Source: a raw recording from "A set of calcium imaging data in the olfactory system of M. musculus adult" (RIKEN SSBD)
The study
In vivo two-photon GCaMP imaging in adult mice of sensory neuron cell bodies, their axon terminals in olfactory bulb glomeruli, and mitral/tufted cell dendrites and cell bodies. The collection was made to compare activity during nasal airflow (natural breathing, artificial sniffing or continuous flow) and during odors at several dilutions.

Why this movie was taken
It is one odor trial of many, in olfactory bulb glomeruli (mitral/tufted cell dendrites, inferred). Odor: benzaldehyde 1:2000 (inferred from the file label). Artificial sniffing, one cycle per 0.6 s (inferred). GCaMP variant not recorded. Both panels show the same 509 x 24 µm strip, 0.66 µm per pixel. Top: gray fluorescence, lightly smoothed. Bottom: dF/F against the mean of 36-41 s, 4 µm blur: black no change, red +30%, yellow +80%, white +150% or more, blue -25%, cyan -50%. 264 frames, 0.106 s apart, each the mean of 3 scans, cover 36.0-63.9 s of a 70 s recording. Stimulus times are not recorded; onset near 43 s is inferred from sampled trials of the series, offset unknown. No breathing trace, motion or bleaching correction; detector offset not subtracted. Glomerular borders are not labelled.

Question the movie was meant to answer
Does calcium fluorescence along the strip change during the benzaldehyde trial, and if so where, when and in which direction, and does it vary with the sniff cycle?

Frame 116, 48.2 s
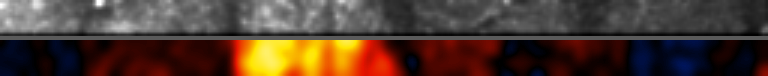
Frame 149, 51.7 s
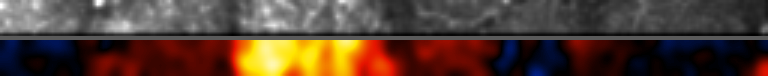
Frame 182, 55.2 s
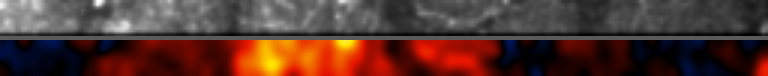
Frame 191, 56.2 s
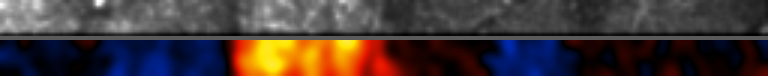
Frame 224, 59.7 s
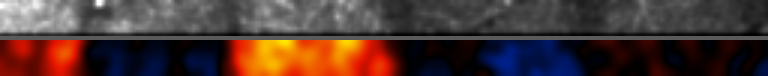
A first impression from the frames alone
First and strongest responders fall below baseline, and lose their airflow ripple, for the rest of the recording. Core tufts peak near +80-110% and run down within a few sniffs. Only narrow parts are below baseline at 49.5-55 s. From about 55.8 s almost the whole core sits at -7 to -9% until 63.9 s with no recovery, and its small airflow ripple is gone although neighbors still cycle. The deficit widens when odor pacing stops, which suggests that remaining odor drive was masking it. Losing both tonic level and ripple fits removal of an airflow-linked input by adapted sensory neurons or presynaptic inhibition. Direct inhibition, or dye loss restricted to these tufts, remains possible. The drop is visible; the mechanism is inference.

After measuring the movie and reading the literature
After an odor, a glomerulus stops following airflow
In one odor trial, the patch of mouse olfactory bulb that answered benzaldehyde first was dimmer than before and showed no detectable pulse in step with the artificial sniffs for at least 8 seconds afterwards, although it had pulsed before the odor and other patches went on pulsing; the cause is untested.

Many olfactory sensory neurons also sense moving air, so glomeruli can pulse with every sniff of clean air. In this strip one stretch pulses by about 10% and the benzaldehyde-responsive core by about 3%, at 0.60 s per cycle.

The tests that would decide the mechanism are missing: no sensory-terminal imaging, no receptor block, no blank or repeat odor trial. The finding stands on one region in one odor trial.

The core responds first (43.42 s), peaks at +96% and runs down to near baseline by 49 s. At 49.5-55 s parts of it are below baseline, and it still cycles, but later in each sniff, as if paced by odor. At 55.4-56.1 s the flank's odor cycling collapses, probably because the odor ends. The core then drops to -8 to -9% in the map, -12 to -13% in the gray panel, below baseline in 13 of 13 cycles. Its ripple falls from 2.82% to 0.19%: 9 of 11 cycles in phase before, 0 of 13 after. The airflow stretch keeps 10.2% (13 of 13) and the right tufts 1.7% (11 of 13). Both parts of the first observation are real.

Lateral drift, averaging and display scaling do not explain this; axial focus was not measurable, but a 10% dimming cannot erase more than nine-tenths of a ripple.

Some measurements cut against a simple story. After an airflow step over the same strip, the core also sits below baseline (13 of 13 cycles) and its ripple shrinks to 60%, though it survives. A post-stimulus deficit is therefore ordinary here; complete ripple loss is what sets the odor trial apart. And during odor the left region, only briefly activated, went below baseline in 9 of 9 cycles with less ripple, then rebounded. That favors inhibition in at least one other place. The immediate flank's ripple is too weak to judge.

I put adaptation of the sensory neurons at 0.48: odor and mechanical stimuli share a cAMP route (PMC7198493) and prolonged odor weakens glomerular output at the periphery (PMC4585128). Inhibition within the bulb follows at 0.38. The movie cannot separate them.

Nearest opened paper is PMC4585128, which measured later odor responses. What is left as new is the loss of the clean-air ripple after odor. The likely source (Iwata et al. 2017) could not be read and may plot this trial, so I class it as a new, unreplicated case of a known kind.

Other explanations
1. Bulbar inhibition, presynaptic or postsynaptic, about 0.38. For: left-region dip and ripple loss during odor with rebound; slow region still active while the core is low (map +73% at 49.5-52.5 s, +39% at 62-64 s); inhibited tufts below threshold lose both signals. Against: the airflow stretch beside the slow region keeps its ripple and is not below baseline as a whole; the left region recovered, the core did not. Selective wiring could explain that. 
2. Intrinsic after-effect in mitral/tufted dendrites, about 0.07. For: follows strong activity. Against: hardly any recovery in 8 s. 
3. Receptor-level inhibition by residual odor, about 0.02. Against: the same core was first strongly excited. 
4. Focus change, drift or local bleaching, about 0.04. For: no correction; apparent 0.75 px (0.5 µm) shift at 49.5-59 s; core detail contrast falls to 0.74 of baseline at 56-60 s and 0.87 at 60-64 s, as defocus could also do. Against: shift is 0.25 px at 60.5-63.9 s while the deficit remains; the step is timed with the flank's offset; surrounding areas do not dim; 10% dimming cannot remove over 90% of a ripple. Axial focus cannot be measured. 
5. Display, averaging, excerpting or decoding, about 0.01: see tried_and_rejected.

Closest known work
Nearest opened: PMC4585128 (passages). Wide-field GCaMP2: glomerular responses to test odors fall after 30 s of odor, responses to nerve stimulation unaffected. Same: odor lowers later glomerular output, at the periphery. Left as new: loss of the clean-air ripple and resting level in the same glomerular region right after odor; not in the passages read. 
PMC7198493 (passages): shared cAMP route; OMP-knockout sensory neurons silenced by repeated odor or mechanical stimuli. Differs: mainly knockout silencing, in slices; odor then lost airflow response in wild-type bulb not in passages read. 
PMC13116878 (passages): awake basal glomerular activity depends on sensory firing and airflow. Differs: plugging and blockers, not odor history. 
PMC7378796 (passages): baseline sniff-locking of sensory and projection neurons. Differs: no loss after odor in passages read. 
PMC6597857 (passages): artificial inhalation, inhalation-linked suppression. Differs: no lasting loss of the clean-air ripple. 
PMC4672005 (opened): the search terms brought up nothing relevant. PMC4299258 (Connelly 2015, cited): not in the open collection, not read.

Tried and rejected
Lateral drift: shifts mostly return by 60.5-63.9 s, deficit does not (first script failed). Local bleaching: surrounding areas at or above baseline, step-like timing. Saturation: 0.04% of gray pixels. Decoding: gray and color panels agree in sign and timing. Averaging of 3 scans (0.106 s) leaves about 5.7 frames per sniff and treats all times alike, so it cannot remove the ripple at one time only; one fixed 36-41 s baseline rescales a pixel by the same factor throughout; region averaging could hide opposing phases, but 15-pixel columns at x 505-565 each fall from 3.2-4.0% to 0.2-0.5%. Excerpting does limit the claim: recovery after 63.9 s is unseen and the baseline is 5 s long. Airflow stopped: rejected. Ripple too weak to detect: rejected, the same measure finds 2.8% in this core before odor, 2.1% in the airflow trial and 1.7% at right. Generic undershoot: partly true for level and, in part, ripple size. 'Only strong responders dip' was rejected as too wide: left dipped too.

